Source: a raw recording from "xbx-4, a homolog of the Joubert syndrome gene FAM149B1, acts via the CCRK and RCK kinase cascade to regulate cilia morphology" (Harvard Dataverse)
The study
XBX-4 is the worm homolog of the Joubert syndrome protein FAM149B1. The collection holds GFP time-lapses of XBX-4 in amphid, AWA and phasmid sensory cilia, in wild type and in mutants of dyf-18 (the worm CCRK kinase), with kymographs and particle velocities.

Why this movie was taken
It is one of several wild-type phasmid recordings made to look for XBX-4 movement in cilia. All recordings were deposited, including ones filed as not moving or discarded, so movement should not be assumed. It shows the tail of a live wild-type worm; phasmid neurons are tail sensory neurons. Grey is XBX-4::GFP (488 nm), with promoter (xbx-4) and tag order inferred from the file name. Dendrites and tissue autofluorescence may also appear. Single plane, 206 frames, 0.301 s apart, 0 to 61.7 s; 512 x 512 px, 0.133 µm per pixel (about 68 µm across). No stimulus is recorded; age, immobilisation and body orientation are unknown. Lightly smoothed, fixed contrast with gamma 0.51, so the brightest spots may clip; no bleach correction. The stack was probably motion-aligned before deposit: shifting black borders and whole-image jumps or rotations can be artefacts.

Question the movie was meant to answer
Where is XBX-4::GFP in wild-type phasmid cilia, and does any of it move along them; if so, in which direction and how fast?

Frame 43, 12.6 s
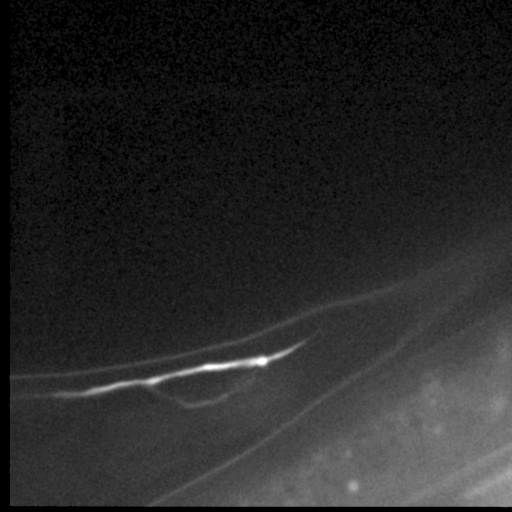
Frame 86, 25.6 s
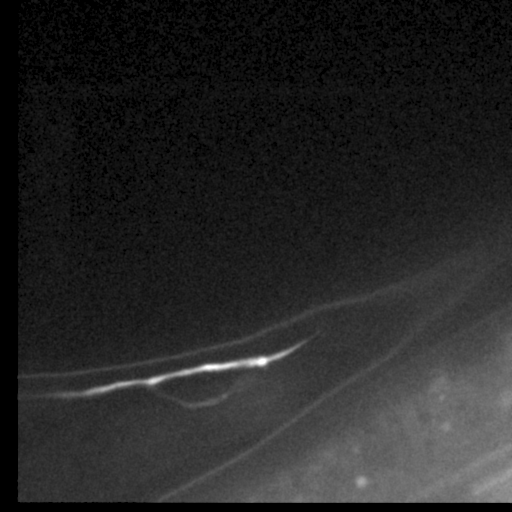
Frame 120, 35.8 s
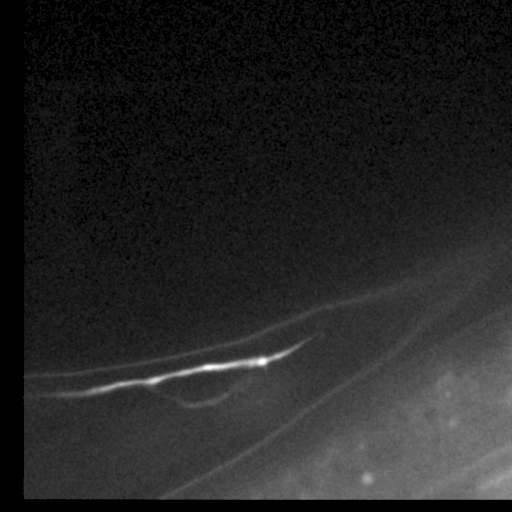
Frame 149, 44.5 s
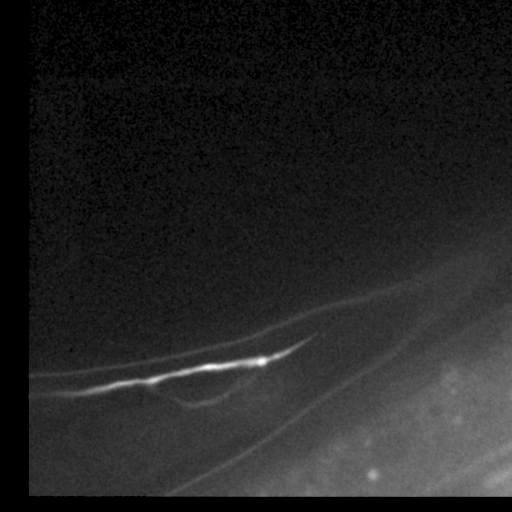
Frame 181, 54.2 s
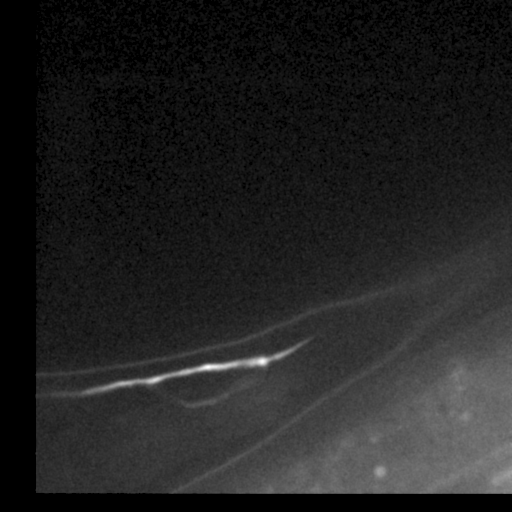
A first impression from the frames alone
A minor fraction of XBX-4 runs tipward in the cilium while the dendritic pattern stands still. Earlier notes followed weak XBX-4::GFP pulses moving tipward at about 0.9-1 µm/s (about 7-11, 19-25, 41-44 and 46.5-52 s), while dendritic swellings kept their spacing for 61.7 s. The still contact sheets cannot show the pulses directly. The tail slide is about ten times slower, so it cannot produce them. Established: anterograde IFT in worm cilia runs near these speeds. Inference: a small part of XBX-4 rides trains over a large non-directed pool, so a movie that looks immobile could be misfiled as not moving.

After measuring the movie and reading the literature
XBX-4 pulses move tipward in tail cilia
In 4 of 7 wild-type cilium paths (3 of 4 movies), faint pulses of the Joubert-syndrome protein homolog XBX-4 travel from base to tip at about 0.6 to 1 µm/s, in the range of ordinary ciliary cargo transport.

Two tests that the interpretation needs cannot be run here: co-movement with an IFT marker, and FRAP or single-molecule tracking to say how much XBX-4 moves. What follows supports directed movement, not those two claims.

In this tail a bright XBX-4::GFP process ends in a swelling and continues as a faint taper about 7 µm long, taken from its shape to be the phasmid cilium. The pattern left of the swelling keeps its place. The taper does not: weak oblique streaks run tipward. Correlation along moving lines peaks at +0.8 µm/s (0.126), with 0.009 baseward and at most 0.030 in shuffled frames; the bootstrap speed is 0.75 µm/s, 0.60 to 0.85. All 4 named intervals exceed their own shuffles, one narrowly, and so do 3 of the 4 stretches between them; 0-7 s does not. This is near-continuous traffic, not four events. Individual pulses are weak: only 2 whole-length tracks pass a strict threshold.

Processing is an unlikely cause. The data are deposited, motion-aligned, lightly smoothed frames, with no averaging of raw frames recorded for this movie; the single plane can confuse brightness with focus. The result is the same with and without correcting the 3 s alignment jitter, and holds across summing widths and detrending windows. The cuticle, the faint loop and off-axis strips show nothing. Lateral position does carry a small tipward signal (0.033 against 0.024), but the intensity signal survives removing position and width. A focus wave that leaves width unchanged is not excluded.

Across wild type, 4 of 7 paths in 3 of 4 movies move tipward: this one, both in wt_205 and one in wt_207. One other wt_207 path is nominally baseward, another is null, and wt_218 is null with unclear anatomy. In dyf-18, 1 of 4 paths moved at 0.30 µm/s, inconsistently in time, too little for a genotype claim.

The ordinary explanation is anterograde intraflagellar transport: IFT-dynein subunits move at 0.75-0.79 µm/s in the middle segment and faster distally, including in phasmid cilia (PMC3112216). Lack of return traffic is weak evidence, since 5% baseward pulses are only just detected. That the moving part is small, and that such movies are misfiled, remain untested.

The finding is not new. The authors' record already describes XBX-4::GFP movement and velocities in these cilia. The paper could not be opened, so speeds cannot be compared.

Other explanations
1) Alignment or drift artefact (about 2%): deposited frames carry a 3 s sawtooth jitter, but realigned and deposited stacks agree (0.126, 0.128), simulated jitter gave at most 0.026, and cuticle, loop and off-axis lines are null. The slide is about 0.09 µm/s.
2) Travelling bend or focus wave (about 5%): lateral position does carry a small tipward signal (0.033 vs 0.024), but width does not (0.015 vs 0.035), intensity and position are uncorrelated at zero lag (0.001), and the intensity signal survives regression of both (0.121). Pulses on one of two overlapping cilia could shift the centroid. Pure focus change without width change is not excluded.
3) Noise or selective reading (under 1%): excluded by shuffles and injections.
4) Directed non-IFT transport or vesicles (about 7%): needs an IFT marker or motor mutants.
5) Biased diffusion (under 1%).

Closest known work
Nearest paper opened: PMC3112216 (passages). IFT-dynein subunits, including DYRB-1::GFP in phasmid cilia, 0.79 µm/s middle and 1.20 distal anterograde. Same: cilia, direction, middle-segment speed. Differs: known IFT machinery, with retrograde motion seen. 
Left as new relative to it: that the moving protein is XBX-4; but the source data record already describes that, so nothing is left as new beyond this movie's numbers.
PMC8692433 (source, not openable): same protein, cilia and measurement by its record.
PMC11043347 (passages): single-molecule entry of kinesins, dynein and tubulin in phasmid cilia; other proteins.
PMC9391949 (passages) and PMC13126320 (passages): XBX-4 genetics and behaviour; no XBX-4 movement in the passages returned.
PMC12237634 and PMC11412320, passages: CCRK/RCK kinases and IFT turnaround; not XBX-4 motion. PMC10281263: interview citing the source.
PMC12086565 and PMC1855366 could not be opened.

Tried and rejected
Counting single tracks: only 2 pass the strict threshold. Train frequency and moving fraction: contrast cannot be converted. Whole-movie indices from movies with jumps were replaced by clean windows, and window and path choices were mine. The 0.2 µm/s peaks left of the swelling were not read as transport. A travelling-bend test was added after the first draft. A first alignment script failed on a library argument. Five other movies were opened, so dyf-18_142 and _150 were not tested.

